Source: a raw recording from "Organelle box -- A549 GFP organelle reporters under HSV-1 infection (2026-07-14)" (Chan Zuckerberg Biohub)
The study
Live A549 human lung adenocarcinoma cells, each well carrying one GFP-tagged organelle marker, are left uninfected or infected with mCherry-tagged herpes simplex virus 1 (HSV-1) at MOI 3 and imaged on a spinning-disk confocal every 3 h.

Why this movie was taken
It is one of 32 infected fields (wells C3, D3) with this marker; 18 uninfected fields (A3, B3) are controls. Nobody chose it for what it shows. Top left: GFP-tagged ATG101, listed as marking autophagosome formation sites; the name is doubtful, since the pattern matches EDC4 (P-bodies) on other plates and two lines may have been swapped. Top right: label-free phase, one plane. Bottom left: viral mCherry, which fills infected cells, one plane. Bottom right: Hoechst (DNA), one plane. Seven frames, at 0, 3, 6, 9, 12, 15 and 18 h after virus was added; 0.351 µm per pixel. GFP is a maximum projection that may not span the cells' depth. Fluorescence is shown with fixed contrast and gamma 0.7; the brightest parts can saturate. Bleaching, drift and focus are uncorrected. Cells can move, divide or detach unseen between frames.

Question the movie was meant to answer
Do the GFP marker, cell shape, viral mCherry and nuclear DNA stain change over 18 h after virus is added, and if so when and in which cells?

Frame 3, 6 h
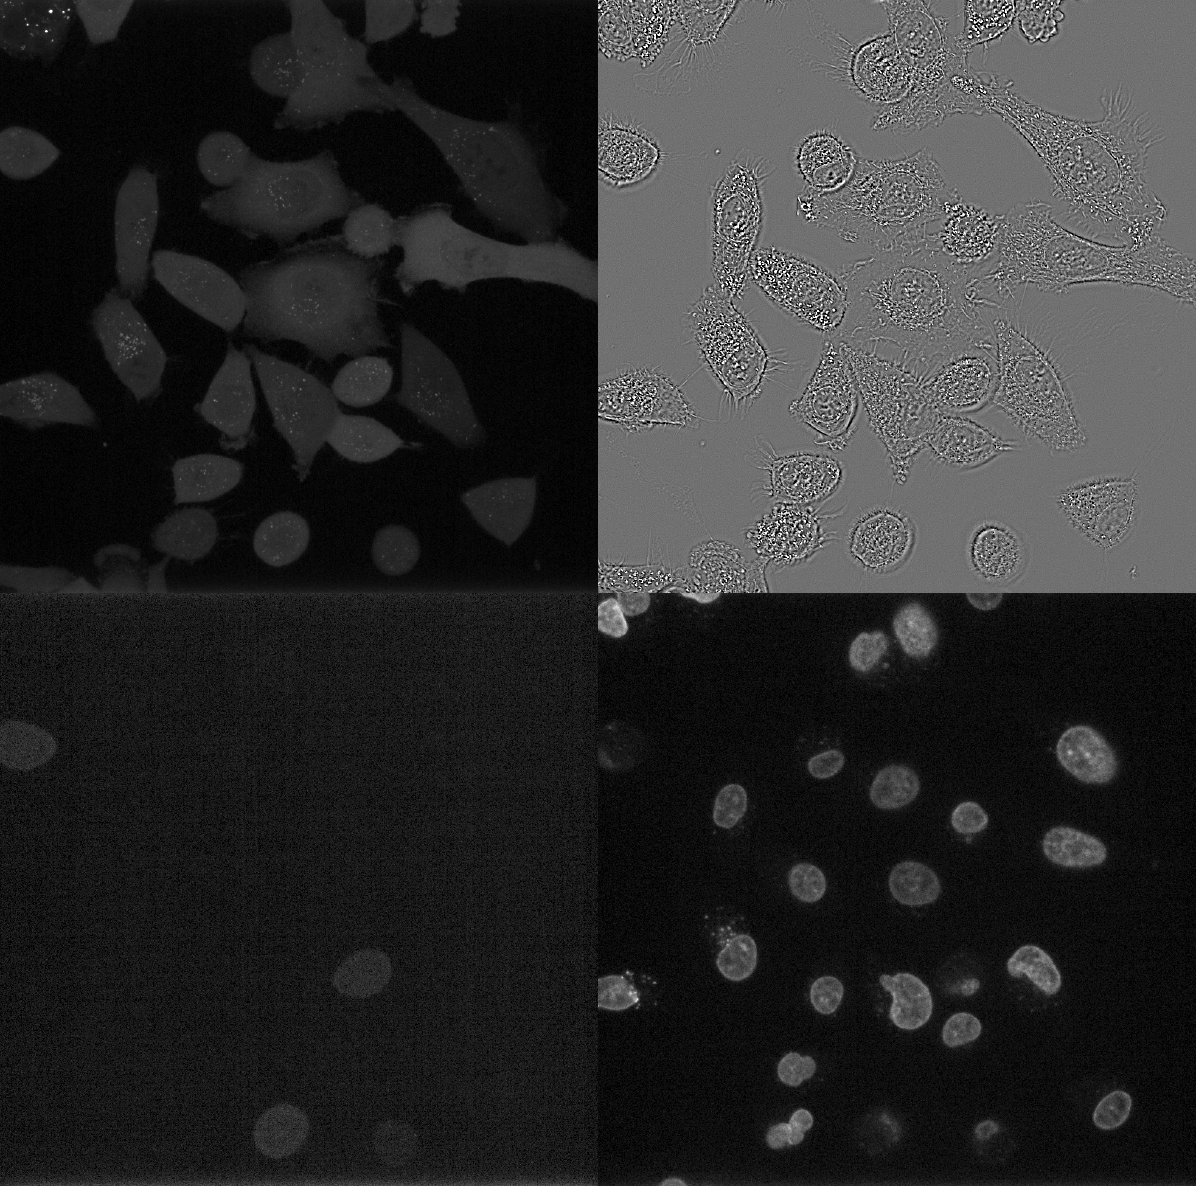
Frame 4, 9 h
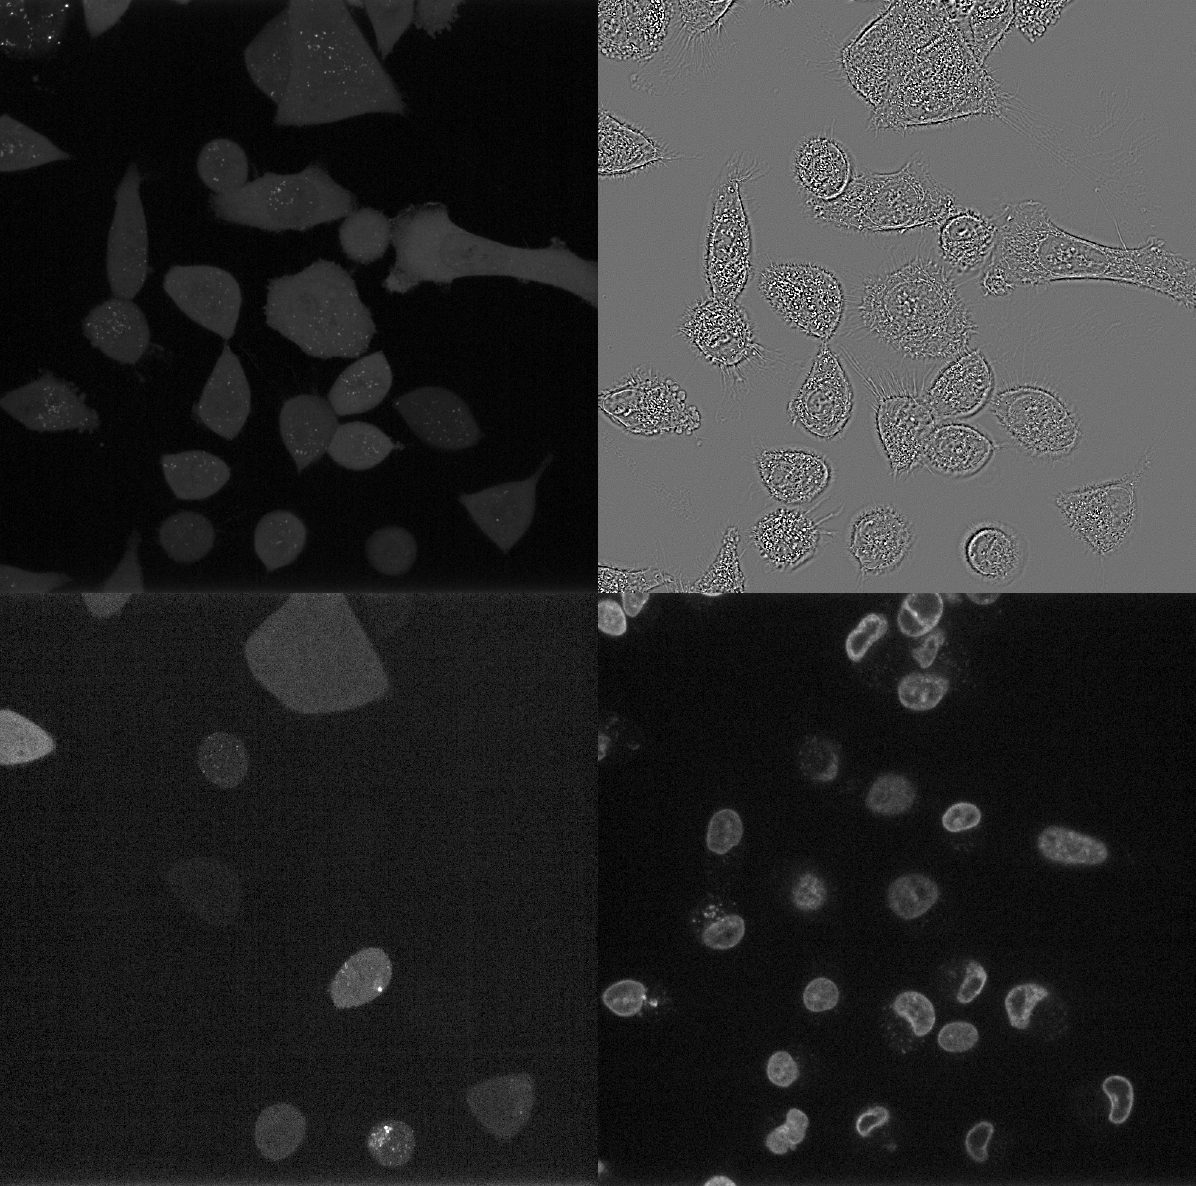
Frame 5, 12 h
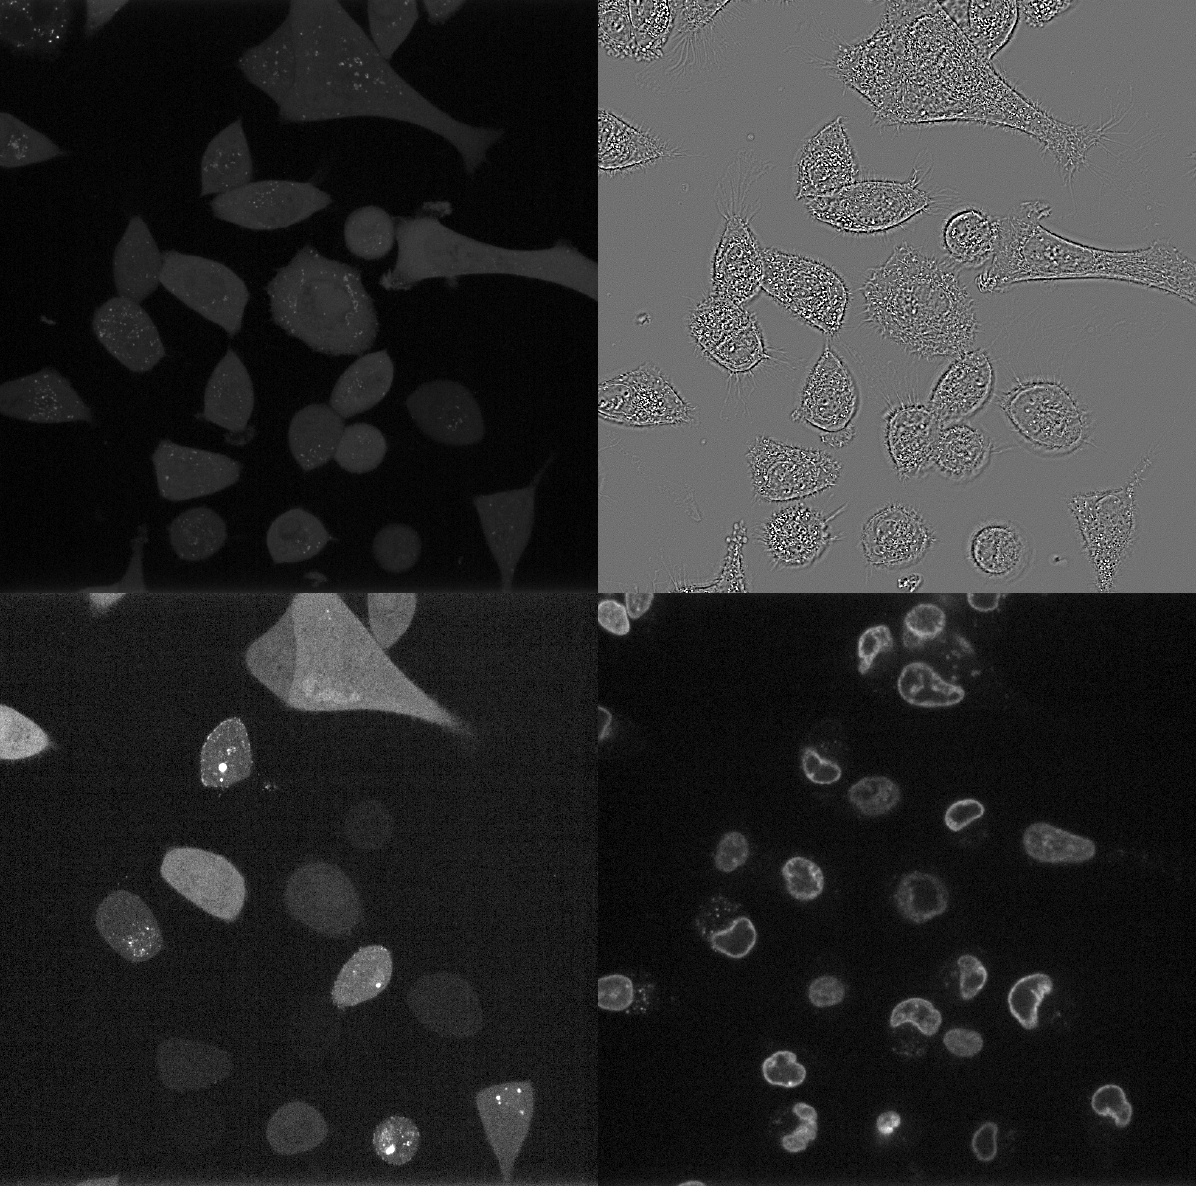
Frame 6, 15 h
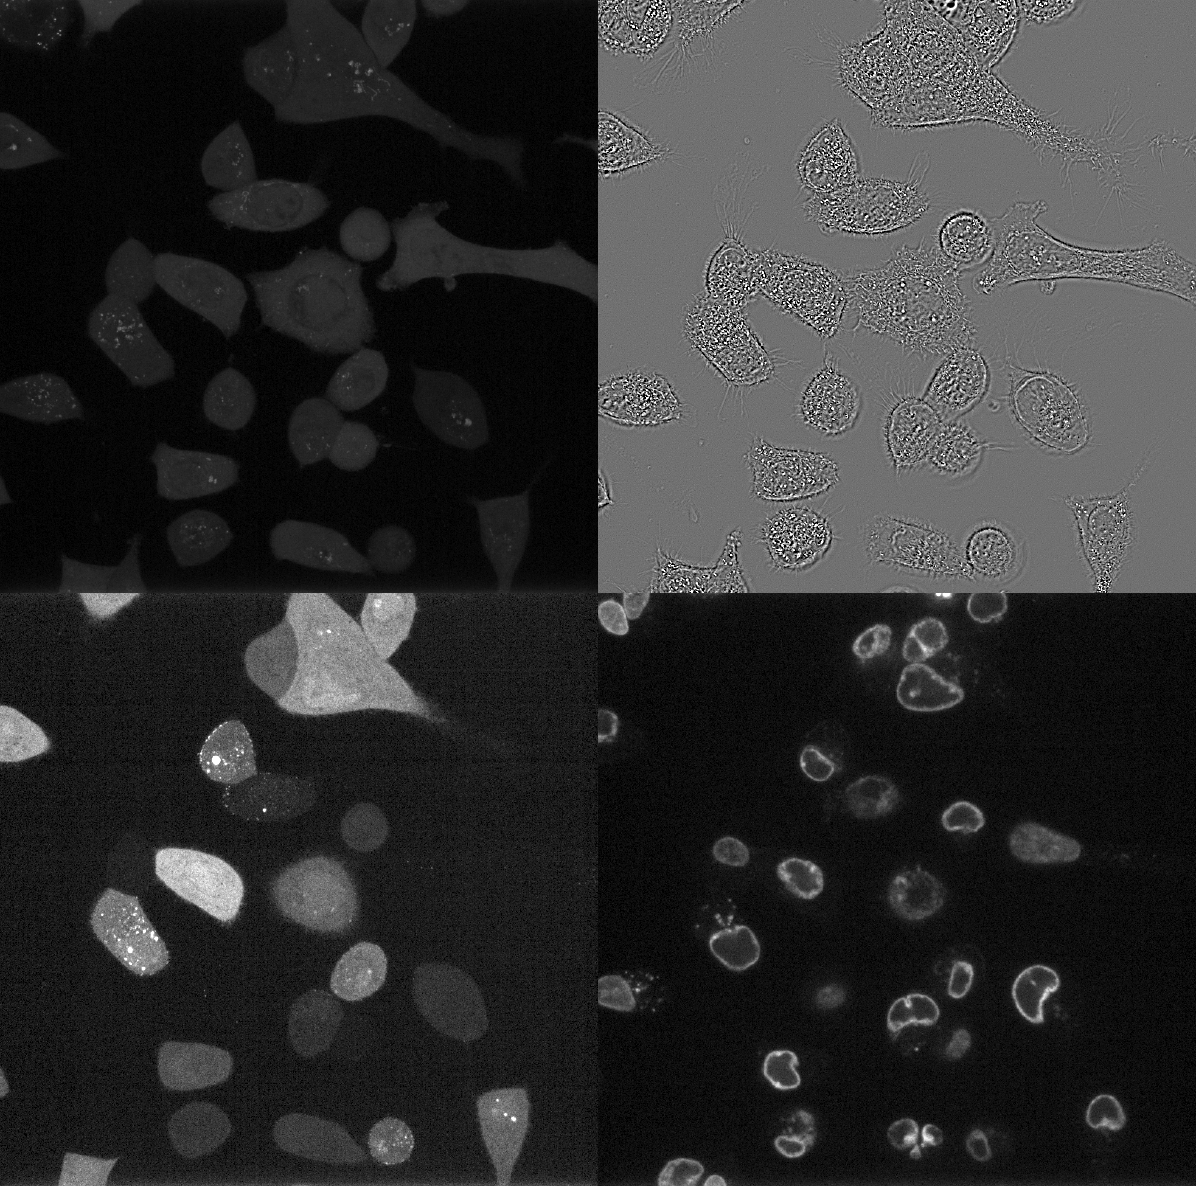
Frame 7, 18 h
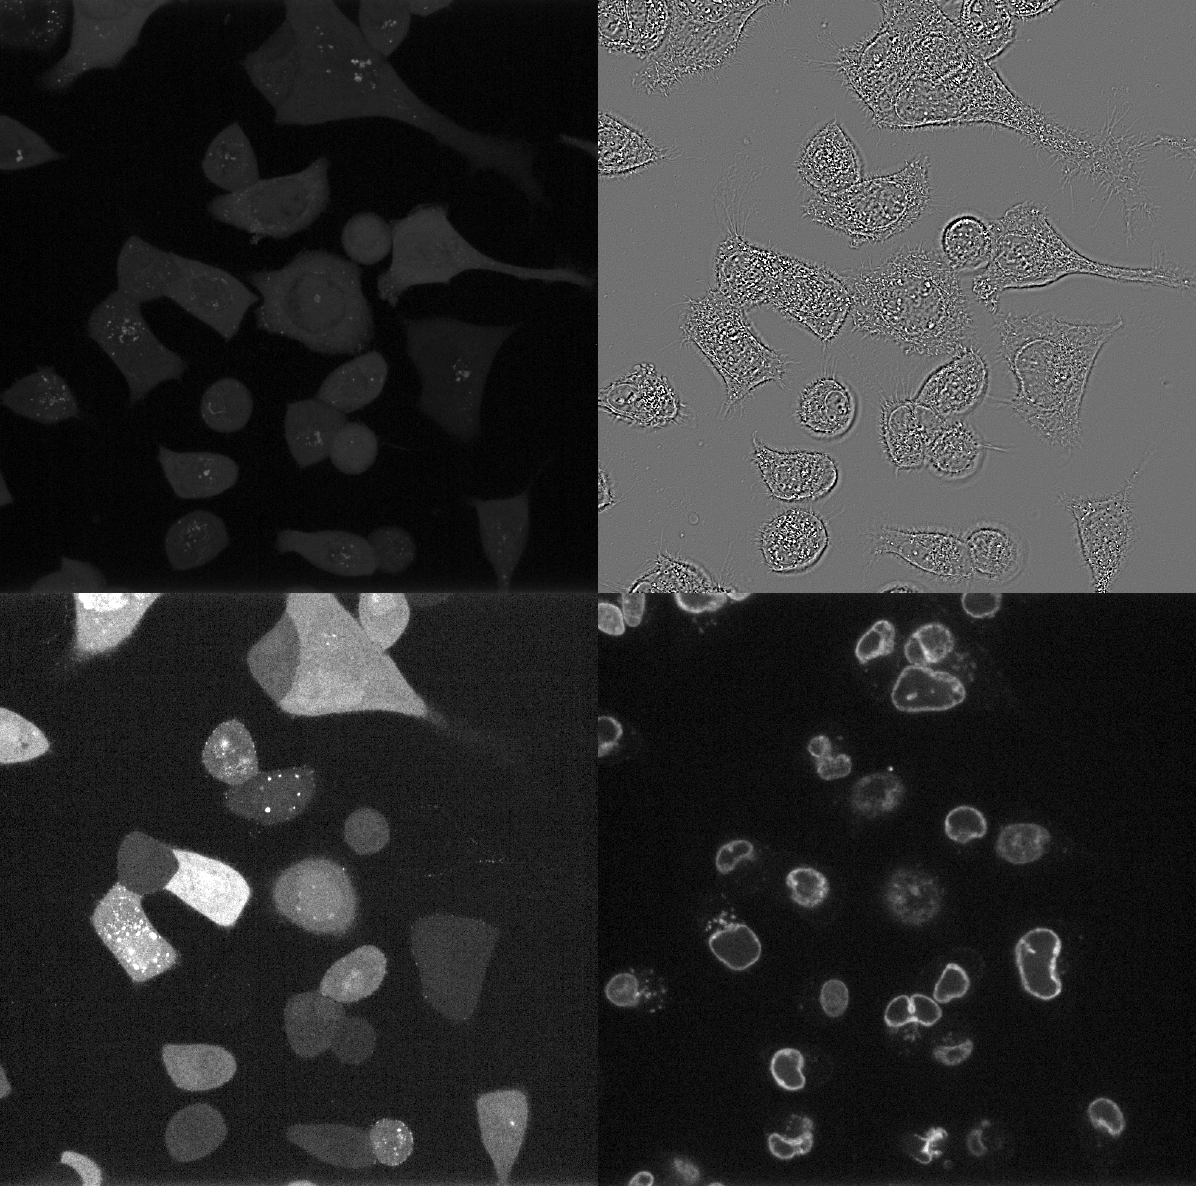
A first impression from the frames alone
An infected cell spreads again after contracting, with its chromatin already cleared to a rim. This cell narrows from 3 to 9 h, is compact at 9 to 15 h, and at 18 h is again a broad angular sheet with a large hollow nucleus and dim mCherry. The upper body and one bottom cell also extend after contracting. Retraction is usually treated as progressive cytopathic effect, but here adhesion recovers while nuclear remodelling proceeds. A transient entry or immediate-early effect on actin and adhesions, separate from late rounding, would explain it (inference).

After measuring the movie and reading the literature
One herpes-infected cell flattens again after shrinking
One lung cancer cell infected with herpes simplex virus shrank to well under half its size by 9-12 h and then doubled its footprint by 18 h while its nucleus was already remodelled by the virus; only 2 of 50 followed infected cells clearly did this, and the cause was not tested.

Two limits come first. The test that would make this a viral effect, respreading more often than uninfected shape change, came out against it: after 9 h, 4 of 118 isolated infected 3 h steps rose at least 1.35x, against 2 of 10 in uninfected fields, one of which is a blebbing cell. The controls are too few and crowded to settle it. And no adhesion, actin, inactivated-virus or dense-time data exist here.

Infected A549 cells lose their flat shape early. GFP cover in the main field falls from 0.62 at 0 h to 0.28 at 9 h, before most cells have clear mCherry, and then stays level (0.30 at 18 h); uninfected fields fill in.

The flagged cell does what the reader said. It is broad at 0-3 h, 715 um2 at 6 h, about 455 at 9-12 h, 511 at 15 h and 892 at 18 h. The single-plane mCherry outline doubles from 478 to 940 um2 between 12 and 18 h, so the GFP maximum projection did not produce it; no averaging is involved, and GFP fading acts the other way. With 3 h gaps, identity is inferred but strong: same notched nucleus, same spot cluster, GFP grey level 23 then 22, and no similar cell nearby. Chromatin is partly cleared at 9 h and a rim by 12 h. The broad shape is seen in the last frame only.

It is uncommon. Of 50 strict isolated tracks in four infected fields, 8 rose at least 1.35x; viewing all of them removed two segmentation errors, one of which I had first taken as support. Of the 6 left, 2 show contraction followed by a rise of at least 1.5x with a hollow nucleus, both in this field. The rest are modest, transient or elongations. D3 gave 0 of 22 but stops at 15 h, when the target had risen only 1.13x. Median 9 h-to-last ratios were 1.09 (1.05 without the merged pair), 0.94, 0.85 and 0.91.

Adhesion recovery is inferred from outline. Nuclear enlargement at 12-16 h is known for HSV-1, and this nucleus grew 1.7x in plane, which may contribute. Early contraction before mCherry fits an early viral effect or an inoculum effect; the record does not say if controls were mock-treated.

No paper comes with the data. The nearest opened work, PMC6249643, notes early rounding and late flattening for vaccinia, and volume oscillation for vaccinia but not HSV. What is left as new is that 2 of 50 HSV-1-infected tracks regain spread area. I found no such report in open titles and abstracts.

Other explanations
1. Another cell moved in: about 3%. For: 3 h gap, 14 um move. Against: matching nucleus, spot cluster and GFP level; no other segmented cell within 33 um matches.
2. Measurement artefact: about 2% for the target, but it did produce 2 of the 8 raw pooled events. GFP fading would shrink, not enlarge, the outline; the single-plane mCherry rise is independent of the GFP projection.
3. Ordinary shape fluctuation: about 45% as the main cause. For: rare (2 of 50), and large rises occur in uninfected steps too (2 of 10). Against: the target's 1.93x is the largest strict pairwise rise among the eye-checked tracks.
4. Swelling or nuclear enlargement: about 30% as a contributor. For: target nucleus grew 1.7x in plane; pooled rho 0.71 over 54 linked cells, inflated by mis-segmentation, including a merged pair. Against: sharp corners and concave edges need more than swelling.
5. Recovery from inoculum or handling: about 20%. For: contraction precedes mCherry. Against: uninfected cover rises over the same hours, though mock treatment is not recorded.
6. Fusion: about 2% for the target (one nucleus, no contact).

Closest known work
PMC6249643 (passages opened), nearest: live holo-tomography of HeLa cells. Same: virus-induced shape change followed live; it cites vaccinia-infected cells rounding early and flattening late. Differs: volume oscillation for vaccinia but not HSV; HSV cytopathic effect from 8-10 h; no respreading in the passages read. Left as new: only that an HSV-1-infected A549 cell can do something similar, in 2 of 50 tracks.
PMC6832731 (passages opened): HSV-1 chromatin marginalisation and larger nuclei at 12-16 h in Vero cells; accounts for the nuclear part.
PMC10317221 (passages opened): HSV-1 rounding as the classical cytopathic effect, attributed to late proteins; no respreading in the passages read.
PMC5086611 (passages opened): equine herpesvirus US3 and stress-fibre breakdown.
PMC13431605 (abstract opening only, a check, not opened): HSV-1 US3 and F-actin.
Nine searches found no HSV-1 respreading report; open titles and abstracts only.

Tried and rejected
Rejected on re-check: the cell at x 307, y 427 in the main movie (435 to 748 um2), which my first draft called a better example; the 18 h outline encloses two cells. The C_3_12 binucleate cell (1,248 to 1,991 um2): the 9 h outline cuts the cell. The upper body: untrackable. The bottom cell: lengthening only. Global thresholding at 0-3 h merged neighbours; phase contouring merged the field; the Hoechst core/rim ratio was unstable for a folded nucleus. Whole-population area in controls rejected because crowded cells segment badly; for the record their median area also moved (A_3_1: 702, 389, 450, 598, 497, 311, 400 um2; B_3_4: 415, 348, 317, 287, 254, 373, 392), despite rising cover. Raw main-field median ratio 1.09 from 9 to 18 h includes the merged pair; without it the listed values give 1.05.

